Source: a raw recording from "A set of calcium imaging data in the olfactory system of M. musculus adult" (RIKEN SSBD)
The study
The authors use two-photon GCaMP imaging in living adult mice to record several stages of the olfactory system, comparing activity during nasal airflow and during odors at several dilutions.

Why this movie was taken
It is one trial of a concentration series that also has blank and guaiacol-mixture trials. The mouse is tracheotomized, with artificial sniffing, one cycle per 0.6 s (inferred). The signal is GCaMP3 in olfactory bulb mitral/tufted cells (dendrites in glomeruli, inferred). Odor: mixture containing acetophenone, 1:300 (inferred from the file label; proportions unknown; the file name suggests guaiacol too). Stimulus times are not recorded; onset at about 55 s is inferred from other trials, and the end is unknown. Both panels show the same 509 x 24 µm strip, 0.66 µm per pixel. Top: fluorescence, gray. Bottom: dF/F against the mean of 48-53 s; black no change, red +30%, yellow +80%, white +150% or more, blue -25%, cyan -50%. 207 frames, 0.106 s apart (each the mean of 3 scans), cover 48.0-69.8 s of a 73 s recording. Motion and bleaching are not corrected; detector offset is not subtracted.

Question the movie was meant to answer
Does mitral/tufted cell calcium change along the strip around odor time, where, in which direction, and is it related to the sniff cycle?

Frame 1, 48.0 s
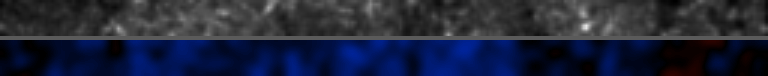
Mitral and tufted cells are the olfactory bulb's output neurons. Each normally sends one apical dendrite into a single glomerulus, where its tuft receives glutamate from sensory axons that share one odorant receptor, while periglomerular and short-axon cells shape that input through inhibition. This strip is about 0.5 mm long, enough to cross several glomeruli, so the mottled GCaMP3 fluorescence with a few bright points probably comes from densely packed dendritic tufts, with darker gaps between them. GCaMP3 reports calcium entering through voltage-gated channels and NMDA receptors, so it follows spiking and synaptic drive with a lag of a few hundred milliseconds. Because the tracheotomy separates breathing from nasal airflow, a pump sets the sniff, and airflow alone can excite sensory neurons mechanically. The odor will test which glomerular groups are excited or suppressed on top of that rhythm.

No odor is expected yet. Calcium is modestly below its 48-53 s average along most of the strip, most clearly in the middle, while a small patch near one end, by a dark gap, sits slightly above it. The broad dip could be the low phase of an airflow-locked oscillation, but a slow baseline drift or slight tissue movement would look the same in one frame.

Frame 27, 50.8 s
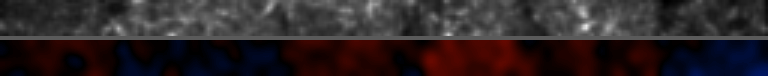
The mitral/tufted dendrites are already oscillating with the sniff, before any odor is expected. Calcium in every stretch rises and falls once per 0.6 s, the nominal sniff period, by roughly 4-8% either side of its mean. Most of the strip peaks near 48.2, 48.8, 49.4, 50.0 and 50.6 s and dips in between, so the initial dip was a low phase of this cycle rather than drift or bleaching. Airflow is the likely driver: respiration-locked bulb activity is attributed mainly to pressure-sensitive olfactory sensory neurons (PMC8007577).

The tissue also behaves as separate units. The far-end dendrites, beyond the last dark gap, lead the broad stretch by about 0.09 s, so that end is already rising at 48.0 and 49.8 s while the rest is low; the stretch just before the central dark gap trails by about 0.05 s. The stretch just past that gap, roughly 70 µm long and about the width of a mouse glomerulus, swings hardest (about +14% and +17% at 50.0 and 50.6 s). Different timing and size on either side of sharp borders suggest glomeruli with their own airflow drive, and the bright tufts stay in place, arguing against large shifts.

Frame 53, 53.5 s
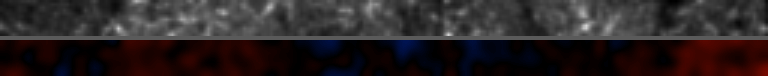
The mitral/tufted dendrites keep cycling around baseline, and no stretch moves into a lasting new state before the expected odor. Calcium is raised along most of the strip at 51.2 s, falls almost everywhere at 52.1 s and is high again by 52.4 s, as the 0.6 s rhythm continues without a missed beat.

The timing differences hold from sniff to sniff. The far-end dendrites peak first, at 51.1, 51.7, 52.3 and 53.0 s, the broad stretch follows by about 0.1 s, and the stretch just before the central gap comes last, so at 52.6 s it is still raised while the far end is already low. A constant order across gaps is what separate glomeruli with different airflow phases should give, whereas movement of the tissue would shift them together.

The size of the rhythm is less constant. The dendrites just past the central gap reach about +10% at 51.2 s but only +4-5% from 51.8 s on. Variable sensory drive or local inhibition could explain this; slight axial movement could contribute, although the neighbors keep their size.

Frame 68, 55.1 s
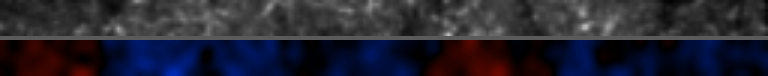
The airflow rhythm continues until 55.0 s, and then two glomerular stretches leave it. Calcium in the stretch just before the central gap peaks near 53.6, 54.2 and 54.9 s and dips near 54.0 and 54.6 s, one cycle per 0.6 s. The far-end dendrites run about 0.15 s ahead of it throughout, peaking at 53.5, 54.1 and 54.7 s, so they are often falling while it is still high. A fixed lead across the gaps suggests glomeruli that receive sensory drive at different phases of the same sniff, and argues against uniform axial movement.

At 55.1 s most dendrites are in their expected low phase. The end opposite the far end and a stretch about 55 µm wide just past the central dark gap are also due a trough, at about -5%, but sit near +5%. This departure of about 10 points is larger than any in the preceding 7 s, although the second stretch had come close. In the no-odor trial of this series neither stretch lifts at this moment. Odor is probably beginning to drive those two glomeruli.

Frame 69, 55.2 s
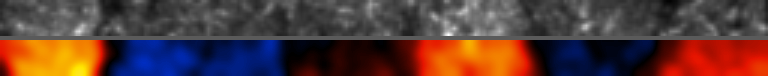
The odor has almost certainly reached the epithelium, and it is driving a subset of glomeruli. In about 0.1 s, calcium in the mitral/tufted dendrites jumps to roughly +60% at the end opposite the far end and almost +50% just past the central dark gap, well above the baseline rhythm and above the small transient (about +10% or less there) seen at this moment in the no-odor trial. Both stretches had already risen out of phase at 55.1 s, the response's leading edge. The far-end dendrites, still low then, reach about +25%. They rise almost as much in the no-odor trial, where a flow change may excite them, so this part is not yet specific to odor.

Each active stretch is about 70-75 µm wide and ends sharply near a dark gap, and its bright tufts brighten in place, as expected if sensory axons sharing a receptor excite one glomerulus's dendrites together. Movement would not respect these borders. Between them, the broad stretch is at about -12%, slightly below any of its airflow troughs, and the others are near baseline. Early inhibition or reduced drive could be starting there.

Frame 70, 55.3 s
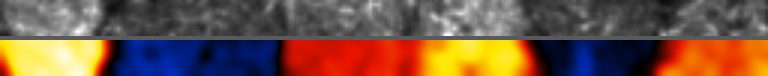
The odor response is building and has recruited a fourth glomerulus. Mitral/tufted dendrites in a stretch about 80 µm wide, on the other side of the central dark gap from the earlier responder, go from near baseline to about +30% within 0.1 s. The rise is nearly uniform and stops abruptly at the broad low stretch next to it, so glomerulus-wide sensory input explains it better than light scattered from the bright neighbor. Its delay probably reflects weaker or later receptor drive, though a weak GCaMP3 signal also takes longer to become visible.

The three earlier responders are still climbing, to roughly +120% at the end opposite the far end, almost +80% past the central gap and +45% at the far end, which is now well beyond its no-odor transient. Between them, two groups of dendrites fail to follow the airflow. By the 0.6 s rhythm both should be rising above baseline now, but the broad stretch stays at about -11% and the other slips to -6%. A missed upstroke fits odor-evoked suppression better than a low sniff phase; inhibition from the active glomeruli and reduced sensory input could each cause it.

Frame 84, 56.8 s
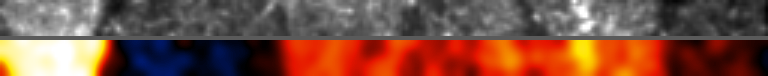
The odor response is changing hands among glomeruli rather than simply growing. The dendrites between the far end and the early responder past the central gap first skip an airflow peak and sink to about -8% by 55.7 s. From 55.9 s they climb in sniff-sized steps, to +33% at 56.1 s and +55% at 56.7 s with a dip between, their bright tuft higher still. Brief suppression thus precedes excitation. Recruitment about 0.8 s after onset suggests slowly building input, as in other glomeruli whose glutamate drive facilitates over successive sniffs (PMC8059884), or release from inhibition.

The far-end dendrites peak at about +73% at 55.6 s and fall to +10% by 56.6 s; the responder past the central gap drops from just over +100% to +45%. The far end turns down before the newcomer rises, so inhibition from it cannot have started that fall; receptor adaptation is likelier. The strongest responder, at the opposite end, stays above +140%.

The broad stretch stays low until about 56.4 s, with small sniff peaks below baseline, so it was suppressed for about two sniffs. The fourth glomerulus pulses between +33 and +61%, now peaking about 0.1 s before the broad stretch instead of just after it.

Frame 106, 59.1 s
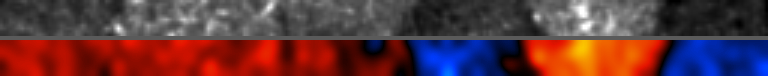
Two of the first responders have switched from excitation to suppression. The dendrites past the central gap fall from about +33% to near baseline by 57.3 s and on to about -12%; the far-end dendrites are below baseline from 57.1 s and reach about -15 to -18%. Both have also lost their sniff rhythm, while the broad stretch keeps swinging with airflow, so a low sniff phase cannot explain them.

These two groups flank the late-recruited glomerulus, which pulses between about +20 and +55%. Lateral inhibition from it, through periglomerular, short-axon or granule cells, would fit, but adapted sensory neurons losing even their airflow drive would too. In other work, suppressed mitral/tufted calcium was nearly always matched by reduced glutamate input (PMC8059884), which favors lost drive.

The broad stretch is now itself excited: its sniff peaks grow from about +20% at 57.2 s to +30% at 59.0 s, with troughs rising to baseline. The strongest responder meanwhile decays over about 2 s, from near +140% to +20%, with sniff pulses on the way down, and the fourth glomerulus declines from 57.1 s. Fading drive, through adaptation or odor offset, could do this; excitation persisting or growing in neighbors favors adaptation.

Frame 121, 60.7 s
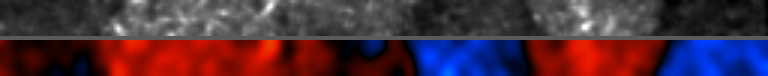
The mitral/tufted dendrites are separating into fading, rhythmic and suppressed glomeruli. The strongest early responder finishes its decay, from about +20% to near baseline, and the fourth glomerulus loses height sniff by sniff, its peaks falling from +22% to +7%, so their odor drive is largely gone.

The broad stretch holds a strong, raised rhythm, swinging between about +3 and +33% and peaking near 59.6, 60.2 and 60.8 s, with a mean near +18%. In the no-odor trial it stays near its baseline rhythm, so odor drive or release from inhibition probably adds to the airflow here.

The late glomerulus stays active without weakening, pulsing between about +18 and +49%. Before odor it rose in step with the broad stretch; now it trails it by a steady 0.13 s, while the fourth glomerulus leads it by about the same amount. Odor has therefore moved the glomeruli to different sniff phases, which movement would not do.

The late glomerulus's two neighbors stay low, near -15 and -18%, with almost no rhythm. Adapted sensory neurons that have also lost airflow drive fit this flatness well, though GCaMP3 could smooth sustained lateral inhibition similarly.

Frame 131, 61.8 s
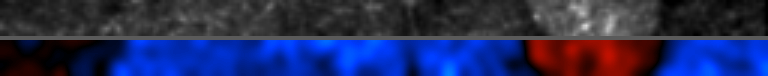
The broad stretch loses its sniff response and joins the suppressed group, most likely because the odor has ended. Its dendrites, still about +31% at 60.8 s, fall smoothly through baseline at 61.2 s to almost -20% by 61.8 s, with a time constant of about 0.4 s, skipping the peak due near 61.4 s. The fourth glomerulus sinks from near baseline to about -21%, and its tufts and the broad stretch's dim in place. The smooth fall looks like GCaMP3 decaying after drive stops. In other odor trials of this series, whichever glomeruli are still active drop at this same time, whatever the mixture or dose, as a shared valve closure would produce.

Airflow has not stopped. The late glomerulus peaks at about +44% at 60.9 s and again, more weakly, at 61.5 s (about +25%), one sniff later, and the rhythm runs on through this time in the no-odor trial. The broad stretch and the fourth glomerulus have thus lost their ordinary airflow response too, which points to adapted sensory neurons or lasting inhibition. The first responder stays near baseline, so a strip-wide focus shift is unlikely.

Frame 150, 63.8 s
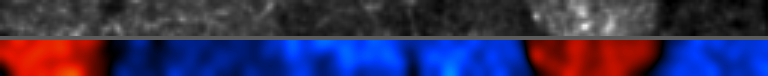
The strongest early responder is being driven again, one sniff-sized pulse at a time. Its dendrites rise from near baseline to about +6% at 62.4 s, +13% at 63.1 s and +29% at 63.8 s, dropping back between peaks. The late glomerulus pulses at 62.2, 62.8 and 63.3 s (about +23%, +26% and +31%), coming roughly 0.2 s after the first responder within each sniff. Repeated pulses in two separate glomeruli show that airflow continues, and their different phases argue against shared movement.

If odor ended near 61 s, the growing pulses would fit sensory neurons recovering from adaptation or inhibition lifting; lingering odor acting on recovered receptors remains possible because the valve timing was not recorded.

Recovery is selective. The fourth glomerulus and both neighbors of the late one stay near -20 to -24% with almost no rhythm, so their suppression now spans several sniffs, although airflow is reaching the bulb. The broad stretch stays near -20% with only a faint ripple until 63.8 s, when it lifts to about -11%, too briefly to call recovery.

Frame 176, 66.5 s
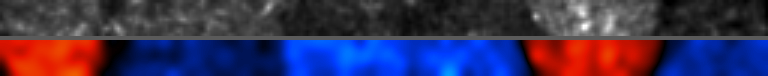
The strongest early responder is recovering beyond its pre-odor level, and the broad stretch has begun to follow. The first responder's sniff peaks grow one after another, from about +39% at 64.3 s to +47, +55 and +66% at 66.1 s, and its troughs climb from about +13 to +34%, so both rhythm and mean are rising. The broad stretch rises with it, about 0.05 s later in each cycle, its peaks climbing from about -6 to +5% and its troughs from -17 to -9%, so partial recovery is under way there.

Recovery from adaptation alone should restore only the modest airflow rhythm; a raised mean and peaks this high suggest residual odor drive or rebound as inhibition lifts. With a threefold stronger dose of this mixture, the same glomerulus is still below baseline at this time, so the return depends on dose and is not simply more odor lingering. The late glomerulus swings between about +15 and +40% without clear growth, lowest near the first responder's peaks.

The fourth glomerulus and the stretch past the central gap remain flat near -22 to -26%, sharply bordered, so release is glomerulus-specific. The far end eases slightly, from about -20 to -14%.

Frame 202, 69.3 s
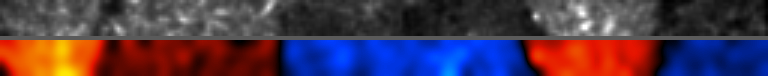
The recovering glomeruli have settled into a rhythmic, raised state, while some neighbors stay silenced. The strongest early responder swings with airflow between about +30 and +69%, its peaks no longer growing (67.4, 67.9, 68.5 and 69.2 s all lie within +64-70%). Its recovery has levelled off, with residual odor, rebound or lasting release from inhibition holding it above its airflow baseline. The broad stretch follows in step and now crosses baseline, its peaks still rising slowly, from about +7 to +18%. The late glomerulus swings between about +17 and +45%, reaching each peak roughly 0.15 s after the broad stretch and 0.2 s after the first responder, so their phases are offset rather than opposite.

The far-end dendrites are regaining an airflow rhythm. Their peaks climb from about -14 to -6%, and they again lead the broad stretch, by about 0.15 s, as a recovering sensory input would. The stretch past the central gap remains flat near -23%, and the fourth glomerulus stays near -20 to -27%, with only faint ripples after 68.5 s. Sustained inhibition or lost sensory drive fits; strip-wide bleaching does not, since neighbors recovered.

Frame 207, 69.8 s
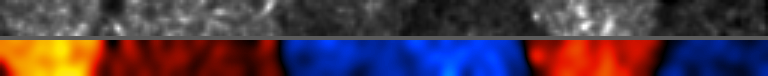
The active glomeruli are completing another sniff cycle, each with its own timing. The far-end dendrites turn first, rising from about -15% at 69.4 s to -5% at 69.6 s before slipping back. Calcium in the strongest early responder's mitral/tufted dendrites falls from about +55% to +32% by 69.5 s and returns to +69% at 69.7 s, and the broad stretch moves with it, from about +13% to just below baseline and back. The late glomerulus bottoms out last, near +15% at 69.6 s, trailing the broad stretch by roughly 0.15 s. It rose in step with that stretch before odor, so its delay has outlasted the likely end of the odor. Receptor kinetics or local inhibition could maintain it.

The fourth glomerulus, long flat, lifts from about -24 to -16% in the last 0.3 s. With its faint earlier ripples this may be the start of recovery, though one small rise is thin evidence. Only the stretch past the central gap stays at about -23% with no cycle, so silence and sniff-locked drive coexist in neighboring glomeruli to the end of the movie.

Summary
Mitral and tufted dendrites gather sensory input glomerulus by glomerulus, while local inhibition and sensory adaptation probably reshape their output. Before odor, every stretch cycled once per 0.6 s, the inferred sniff, with fixed lags between glomeruli, so airflow alone probably drove them.

From 55.1-55.2 s, almost certainly with odor arrival, three glomerular stretches rose within about 0.1 s, a fourth followed at 55.3 s and a late one at 55.9 s. The strongest, at one end, passed +150%. The broad stretch and the late glomerulus were first held below their rhythm, then excited. From about 57 s the late glomerulus's two neighbors fell below baseline and lost their rhythm, to about -15 to -20%, while it kept pulsing. The strongest responder faded to baseline by 60.7 s. Near 61 s the broad stretch, the fourth glomerulus and part of the late glomerulus's drive dropped together. Active glomeruli drop at this time in other odor trials too, so odor probably ended then.

From 62.4 s the strongest responder returned in sniff-sized pulses, levelling off near +30-70% by 67-69 s. The broad stretch recovered its rhythm, and the far end began to. The stretch past the central gap stayed silent to 69.8 s; the fourth glomerulus stirred only at the end.

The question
Yes, calcium changes around odor time, in both directions and glomerulus by glomerulus. Excitation appears from 55.1 to 55.9 s in five stretches, and in the broad stretch from about 57 s. A small transient also occurs near 55.2-55.4 s in the no-odor trial, up to about +23%, so part of the far end's first rise may not be odor. Suppression comes early (the broad stretch, 55.2-56.4 s) and late: 59.1 s shows the late glomerulus active between two low neighbors, and 63.8 and 69.8 s show low and active stretches with sharp shared borders.

It is related to the sniff. The 0.6 s cycle runs through the whole movie, but odor changes its size and phase by glomerulus: some grow, some lose it for many sniffs, and some shift by 0.1-0.2 s. In the no-odor trial size and lags stay nearly constant, so these changes are not drift. Sniff and odor times are inferred, and trials are single and uncorrected, so absolute phase and the role of acetophenone remain open.

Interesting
1. The late glomerulus is recruited more than one sniff after onset, and its neighbors later fall to suppression. The far-end neighbor starts falling before the newcomer rises, so lateral inhibition from it cannot have begun that fall, though it could deepen or hold it. Adaptation is the simpler guess, and in other work suppressed mitral/tufted calcium usually mirrors reduced glutamate input (PMC8059884). Imaging sensory axons in the same glomeruli, or blocking local GABA receptors, would test it.

2. The strongest responder decays to baseline during odor, then pulses above its pre-odor level after the likely offset. At a threefold stronger dose it stays silent to the end. Slower recovery from stronger adaptation fits the silence, but the overshoot needs lingering odor or rebound from inhibition. The return is clear, its cause unknown. Recorded valve and odor-sensor traces, with varied odor durations, would separate these.

3. The late glomerulus rises in step with the broad stretch before odor, trails it by about 0.13 s during odor and by 0.15 s to the end. Similar delays of about 0.1-0.2 s appear in the other odor trials examined, but not in the no-odor trial. The fourth glomerulus shifts the other way, from 0.05 s behind to 0.1 s ahead, while odor lasts. The shifts are well supported over many sniffs; receptor kinetics or inhibition as the cause is a guess. Slow GCaMP3 decay on a changing response could add to them. Faster imaging aligned to pump signals, at several flow rates and odor doses, would test whether this timing carries odor information.

